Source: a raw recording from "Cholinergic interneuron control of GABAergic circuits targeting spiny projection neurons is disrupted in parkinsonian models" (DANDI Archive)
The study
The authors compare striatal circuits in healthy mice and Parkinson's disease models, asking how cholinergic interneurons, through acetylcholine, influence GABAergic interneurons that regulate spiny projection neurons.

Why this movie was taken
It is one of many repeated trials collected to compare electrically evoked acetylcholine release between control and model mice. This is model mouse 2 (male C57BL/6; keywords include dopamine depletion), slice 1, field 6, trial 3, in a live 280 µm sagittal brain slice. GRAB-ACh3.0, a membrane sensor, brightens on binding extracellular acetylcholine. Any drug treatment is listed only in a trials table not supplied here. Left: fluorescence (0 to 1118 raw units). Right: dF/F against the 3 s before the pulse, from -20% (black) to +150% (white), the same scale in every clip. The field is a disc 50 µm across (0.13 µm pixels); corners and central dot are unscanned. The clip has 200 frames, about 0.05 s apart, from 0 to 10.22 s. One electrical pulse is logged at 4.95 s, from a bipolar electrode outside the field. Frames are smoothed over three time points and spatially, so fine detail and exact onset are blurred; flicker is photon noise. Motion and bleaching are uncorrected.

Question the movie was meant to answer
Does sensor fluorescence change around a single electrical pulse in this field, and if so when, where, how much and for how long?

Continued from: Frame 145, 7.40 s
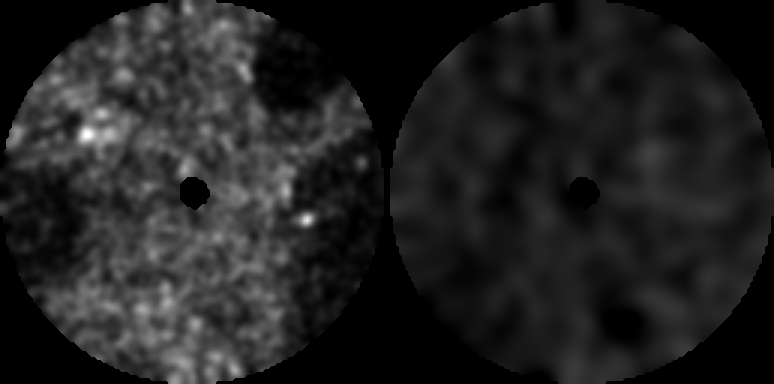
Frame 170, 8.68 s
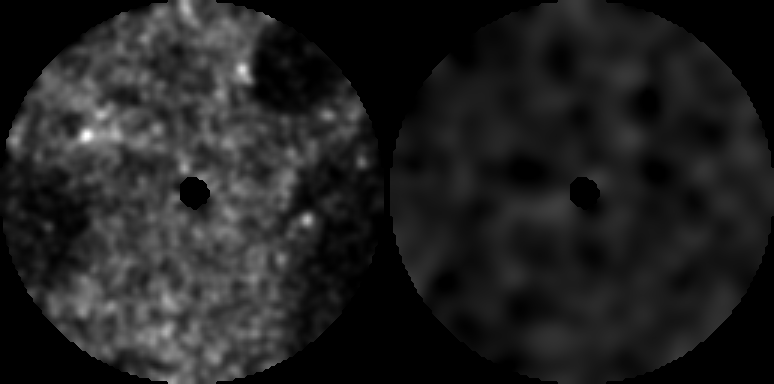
Acetylcholine in the neuropil stays near its pre-pulse level through 8.68 s, about 3.7 s after the pulse. Most faint patches in GRAB-ACh3.0 dF/F move or vanish within about 0.2 s, so there is no sign of a late second release or a slow tail. The neuropil average has drifted to about -2 to -4%, but this continues the slow, slackening decline that began before the pulse. Bleaching explains it better than a delayed fall in acetylcholine. Any tonic release from cholinergic interneurons is probably back in balance with breakdown by acetylcholinesterase, although a small lasting change would be hidden.

The dip in the lower neuropil at 7.40 s is absent at 7.81 and 8.01 s, but another returns near the same place at about 8.3 s and is gone by 8.47 s. Noise on a locally small baseline explains this better than repeated acetylcholine loss. The isolated bright spot is slightly raised in dF/F at 8.47 s and dimmer in the raw signal at 8.68 s, while its surroundings do not follow; noise or a slight focus shift is likelier than release.

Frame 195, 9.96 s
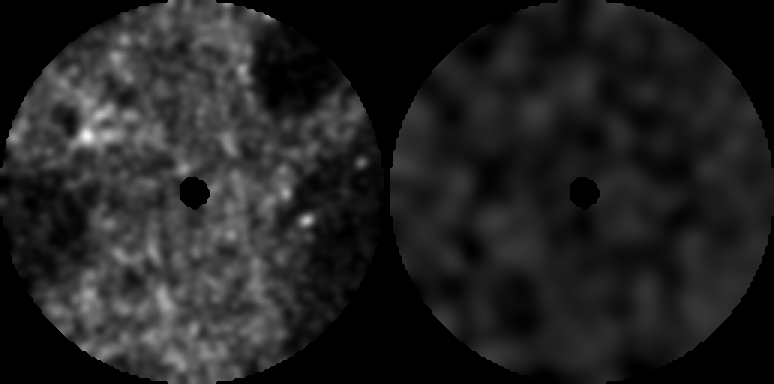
Acetylcholine in the neuropil stays near its pre-pulse level through 9.96 s, about 5 s after the pulse. GRAB-ACh3.0 dF/F averages about -2%, and its faint patches come and go within about 0.2 s. One beyond the isolated bright spot at 9.55 s, in the right sensor-poor area, and another in the neuropil strip at 9.76 s both vanish by the next frame about 0.2 s later, so neither supports spontaneous release.

The neuropil is about 2% dimmer than its average just before the pulse and about 7% dimmer than at the start, a slow loss that fits bleaching, and the sensor-poor areas hold their place. The fall of more than 50% within a second after the peak is far too large and fast for bleaching or drift. The return to baseline therefore probably reflects real clearance of acetylcholine, with sensor unbinding.

So far, the field shows one brief, broad release episode, largely cleared within about a second, with no detectable later release or lasting shift beyond the bleaching trend. This trial alone cannot show whether dopamine depletion altered the size or decay; that needs the control mice and the drug table.

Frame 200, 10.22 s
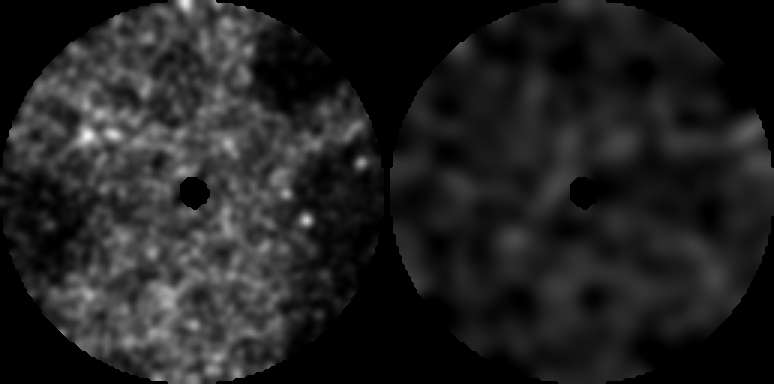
Acetylcholine in the neuropil ends the recording near its pre-pulse level, about 5.3 s after the pulse. GRAB-ACh3.0 dF/F averages about -2% through 10.17 s, in line with slow bleaching. The coarser mottling at 10.22 s probably reflects noise, since the last frame has no later scan to smooth with, so it is not good evidence of renewed release.

The outer end of the neuropil strip brightens at 10.17 s and reaches roughly 30% at 10.22 s. The raw signal there, and the outer bright point beside it, also brighten. Excursions of about 25% occurred at the same place at rest, near 2.4 and 2.7 s, so noise at the rim or a slight focus shift is likelier than spontaneous release, and the clip ends before persistence can be tested.

Overall, one pulse was followed by broad acetylcholine release, with central dF/F peaking near 60-75% within about 0.1 s. The signal halved about 0.3 s after the pulse, then decayed with a time constant near 0.3 s and was nearly gone by 1 s. This fits synchronous axonal release followed by rapid clearance, probably by acetylcholinesterase.

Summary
Cholinergic interneurons supply striatal neuropil with acetylcholine through very dense axons, and acetylcholinesterase removes it quickly. GRAB-ACh3.0 on the surrounding membranes reports the balance, here relative to an unknown tonic level. From 0 to about 4.83 s no release event was detectable, only a slow dimming of about 1% per second that fits bleaching. Around the 4.95 s pulse, sensor signal rose across nearly all the neuropil within about 0.1 s. The centre led the rim by up to a frame, both rising and falling, but most other fields opened from this data set also led at the centre, so this probably reflects scan order rather than a travelling front. The pattern fits many axons releasing almost together. Central dF/F reached about 60-75% at 4.98-5.03 s, fell to 40-55% by 5.14 s and 25-40% by 5.24 s, and was near 0-8% by 5.80 s. The decay was close to exponential, with a time constant near 0.31 s. Two other fields from the same mouse fell faster, at about 0.2 s, so sensor unbinding alone is unlikely to set this decay. Differences in clearance by acetylcholinesterase, in release or in drug treatment could contribute. The sensor-poor areas, probably cell bodies, vessels or fibre bundles, brightened little, but they hold little sensor and the display damps them, so they say little about acetylcholine there. No second broad release was detectable through 10.22 s, although small changes in tonic acetylcholine could be hidden by the bleaching.

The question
The movie answers clearly that fluorescence changes around the pulse, and its approximate size and duration. Frames from 4.93 to 5.03 s show the rise, 5.08 to 5.80 s the decay, and 6.11 s the near-complete recovery. The response filled the sensor-bearing neuropil, averaging a peak of about 58% (60-75% centrally, locally about 100%), halved about 0.3 s after the pulse and was nearly gone by 1 s. Exact onset is only partly answered: smoothing and scan timing blur it, so the central lift at 4.88 s and the rise at 4.93 s do not show release before the pulse. One trial, with drug treatment unknown, cannot show any effect of dopamine depletion.

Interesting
1. The neuropil strip between the rounded, probably somatic, area and the right sensor-poor area peaked only slightly above the centre but halved about 0.1 s later than most of the neuropil. A small patch bordering the left sensor-poor area peaked early, fell, then stood near 30% from about 5.4 to 5.7 s while its surroundings returned to baseline. Clearance or release may differ over micrometres. Moderately sure of the strip, less of the patch, unsure of the cause. Test: average repeated trials of this field, then repeat with acetylcholinesterase blocked.

2. Part of the upper-left neuropil responded weakly, near 20-30%, throughout the peak. It lies on some of the brightest resting membrane, so unresponsive fluorescence probably lowers its dF/F, but its absolute rise was smaller too. Moderately sure of the difference, unsure of its cause. Test: normalise to a saturating agonist response.

3. No undershoot beyond bleaching followed the response, although cholinergic interneurons often pause after synchronous activation. That pause is reported absent after chronic nigrostriatal lesions (PMC12187130), so its lack would fit dopamine depletion, but tonic acetylcholine may be low or the pause hidden. Low confidence. Test: record interneuron firing simultaneously and measure the tonic signal by blocking the sensor, in control and model slices.

